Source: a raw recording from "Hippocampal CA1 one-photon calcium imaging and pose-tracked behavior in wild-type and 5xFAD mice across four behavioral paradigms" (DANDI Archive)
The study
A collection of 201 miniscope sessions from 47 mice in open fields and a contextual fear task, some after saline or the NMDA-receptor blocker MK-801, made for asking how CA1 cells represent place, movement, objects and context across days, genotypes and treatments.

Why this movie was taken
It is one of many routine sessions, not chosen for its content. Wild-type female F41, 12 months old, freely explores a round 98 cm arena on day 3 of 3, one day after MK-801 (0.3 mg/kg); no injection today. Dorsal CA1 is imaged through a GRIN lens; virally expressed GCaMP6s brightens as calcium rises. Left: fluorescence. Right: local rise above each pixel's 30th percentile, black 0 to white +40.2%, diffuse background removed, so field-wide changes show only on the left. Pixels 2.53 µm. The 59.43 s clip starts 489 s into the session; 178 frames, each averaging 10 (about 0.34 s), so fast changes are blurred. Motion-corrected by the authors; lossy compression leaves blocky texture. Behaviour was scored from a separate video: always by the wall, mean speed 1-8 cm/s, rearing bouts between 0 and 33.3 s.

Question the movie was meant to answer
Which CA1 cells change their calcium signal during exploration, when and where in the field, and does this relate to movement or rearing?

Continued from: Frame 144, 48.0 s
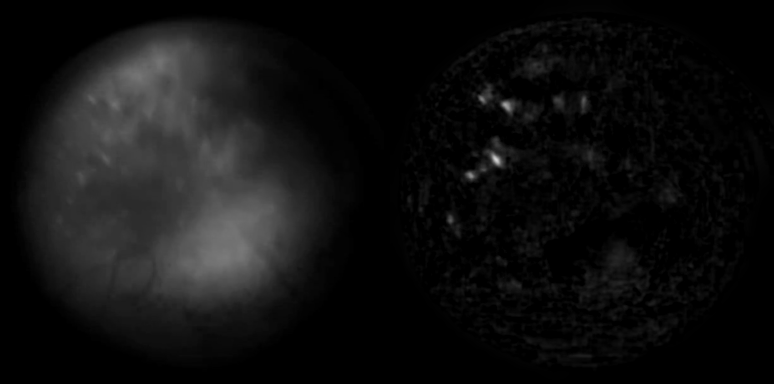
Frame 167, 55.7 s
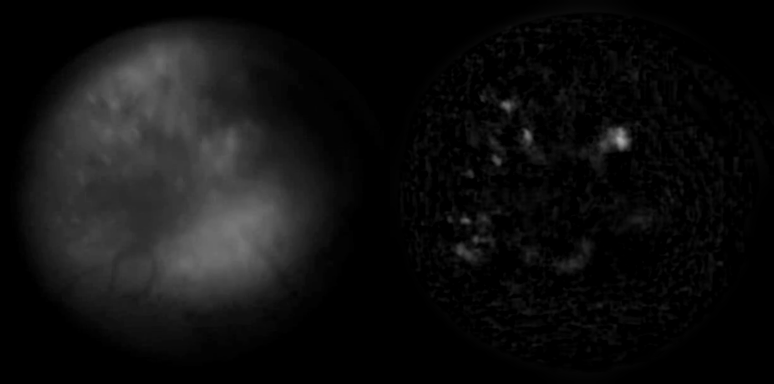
CA1 spends most of this interval clearing calcium, then recruits separate groups between 54.4 and 55.7 s. The upper-arc pair fades by 50.7 s and the strong soma above the left-flank cell dims over several seconds, whereas the brighter upper-left soma holds until 54.4 s, probably through repeated spiking. The remnant of the lower-right event blends into background by about 51.7 s without re-expanding, which supports a confined event that has now been cleared.

Beside the strong soma, a faint band grows from 50.7 s, shows two lobes by 53.1 s and leaves a compact source by 55.7 s, perhaps processes or dim neighbours and then one cell's burst. A small lower-left cell peaks more briefly near 51.7 s.

By 55.7 s a broad, two-part source flares upper-right of the dim centre, brightening in the raw fluorescence too, so adjoining cells probably fired together. The lower-left cluster rises as well, but the vessel loops sharpen, so refocusing may contribute there. A weak curved source at the dim centre's lower edge appears by 54.4 s and changes shape, so its origin is unclear.

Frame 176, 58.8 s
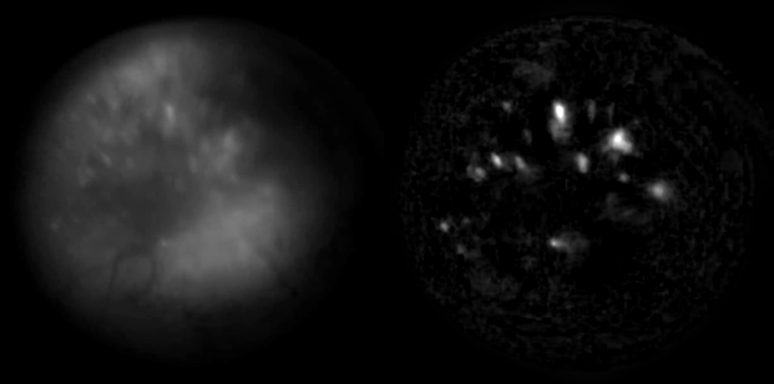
CA1 ends the clip with its widest recruitment since the group near 12-13 s, but cells around the dim centre join in steps over about two seconds. A thin, elongated upper source leads, appearing by 56.4 s and fading after 57.1 s. Its left neighbour, faint at 57.1 s, climbs to saturation by 58.4 s and stands out in the raw fluorescence, while a diffuse tail grows beneath it, perhaps a process or a dimmer cell. The two-part source strengthens again from 57.1 s, so repeated spiking probably sustains it, and a right-flank source rises steadily alongside. The far-left cell of 13-20 s also fires again from about 57 s, within a couple of pixels of its old position.

By 58.8 s, two left-flank cells and one on the inner margin become compact and bright, while the upper-left soma and its neighbour fade. These staggered, opposite trends favour selective firing over refocusing alone. The mouse speeds up from 2 to 8 cm/s at 56-58 s, so movement or a new location is a plausible shared drive; scored rearing ended long before.

The weak curved source fades by 57.8 s and a compact spot with a tail appears nearby at 58.4 s, probably a separate cell. The large lower-right event does not return.

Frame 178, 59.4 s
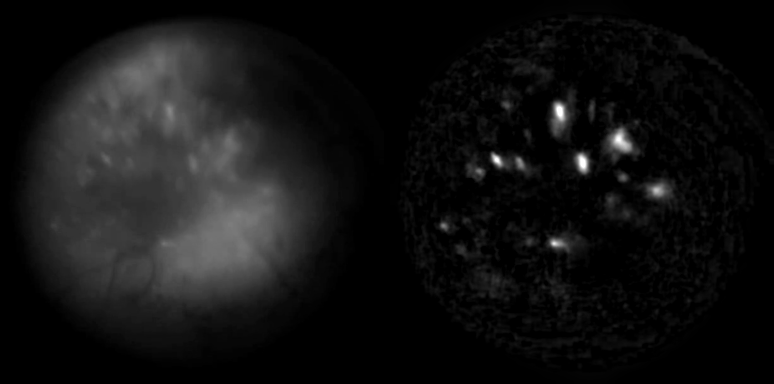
CA1 ends the clip with the latest group still largely on the rise, while only a few members level off or start to clear. The cell on the dim centre's upper-right inner margin climbs from moderate to near saturation between 58.8 and 59.4 s and becomes distinct in the raw fluorescence, so it is probably in mid-burst. The right-flank source, the brighter left-flank cell and the compact spot at the lower edge also strengthen. The upper elongated cell stays clipped, which hides its course, while the two-part source eases slightly and the second left-flank cell levels off. The vessel loops hold nearly still, so refocusing is unlikely to explain these rises.

Taken together, the clip shows selective, staggered recruitment with occasional shared onsets, plus one confined, slow lower-right event unlike ordinary somatic bursts. The recruitment after 33.3 s shows that rearing is not required. The fastest spells at 12-16 and 56-58 s bring broad recruitment, but so do the clip's nearly motionless start and 21-23 s, so movement alone does not explain it. Place tuning could explain part of the turnover, which only position tracking over repeated passes could show.

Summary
Dorsal CA1 encodes experience with sparse groups of pyramidal neurons. Spike bursts let calcium in, GCaMP6s brightens, and slow clearance and sensor unbinding stretch the decline over seconds. About twenty somata were already raised at 0 s. Activity then passed between cells with staggered timing. Larger groups joined at 11.4-13.1, 21.5-22.5, 24.9-29, 41.0-43.6 and 54.4-59.4 s, separated by clearance-dominated periods such as 15-20.1 and 45-54 s. Neighbours often rose and fell in opposition, so drive was selective, although some onsets were shared. The raw fluorescence also rose by about a fifth across the whole field at 12-16 s, which could be neuropil calcium or an optical change.

One event differed. From 28.5 s, a large, blurred lower-right source climbed for about five seconds, peaked at 33.2-33.6 s and dimmed from 33.9 s. Its peak moved to the lower-left flank at roughly 20 µm/s, stalled there by about 39 s, and the signal blended into background by about 51.7 s, without returning. The clip ended with cells around the dim centre in fresh bursts.

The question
The movie answers this partly. It shows when and where calcium changed: lower-left and upper-arc cells at 0-7 s, a broad group at 12-13 s, the far-left, left-flank and upper-arc cells at 13-20 s, lower-left and upper sources at 21-23 s, the lower-right event at 28.5-51 s, left-flank cells at 41-48 s, and cells around the dim centre at 56-59 s. With the scored bouts and speeds, no firm behavioural link emerges. Of 70 detected onsets, 17 fell in rearing, against about 13 when the bouts are shifted in time, and recruitment at 41-44 and 54-59 s followed all rearing, so rearing is not required. The groups at 12-13, 26-29 and 56-59 s came with faster movement (5-8 cm/s), but those at 0-1, 21-23 and 41-44 s came at about 2 cm/s. Summed rises correlated only weakly with speed (rank correlation 0.42 over thirty 2-s bins; one of 29 time shifts did better). The field-wide glow followed speed somewhat better, mostly through one episode. The lower-right event began between rearing bouts. Place needs position tracking and repeated passes.

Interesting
First, the lower-right event rose slowly, shifted about 110 µm in six seconds and stayed confined to a patch about 120-185 µm wide. This resembles the aberrant calcium microwaves reported in CA1 after viral expression of calcium indicators, which are slow (5-25 µm/s), plateau-like and 200-300 µm wide (PMC11265795), although those used the synapsin promoter and this virus uses CAG. CAG is a ubiquitous promoter that can also label presumptive astrocytes (PMC8426581), so astrocytes join deeper cells and neuropil as possible sources. A comparable slow, shifting event occurs in a saline-treated wild-type mouse of this dataset, so residual MK-801 is not needed to explain it; none appears in a clip of this mouse a month earlier. I am confident in the slow rise and shift, and moderately in the microwave reading. Full-rate kymographs, searches for recurrence across sessions, and mice with sparser or lower-titre expression would test it.

Second, a far-left cell was active around 13-20 s and fired again from 57 s at the same position, whereas the far-left source at 41-48 s had its core about 20 µm away and was probably a neighbour. The mouse covered under 1.8 m in the whole clip, against a wall of about 3.1 m, so it did not complete a lap; place tuning would require turning back or several fields. Cell extraction with aligned position would test this.

Third, adjoining somata sometimes fired nearly together (21.5-22.5 and 29.9-30.2 s). One member of each pair had earlier been active without the other, so they are probably two cells rather than one blurred cell. Shared input is possible, but optical crosstalk could exaggerate the synchrony. Two-photon imaging and correlation against distance would separate these.

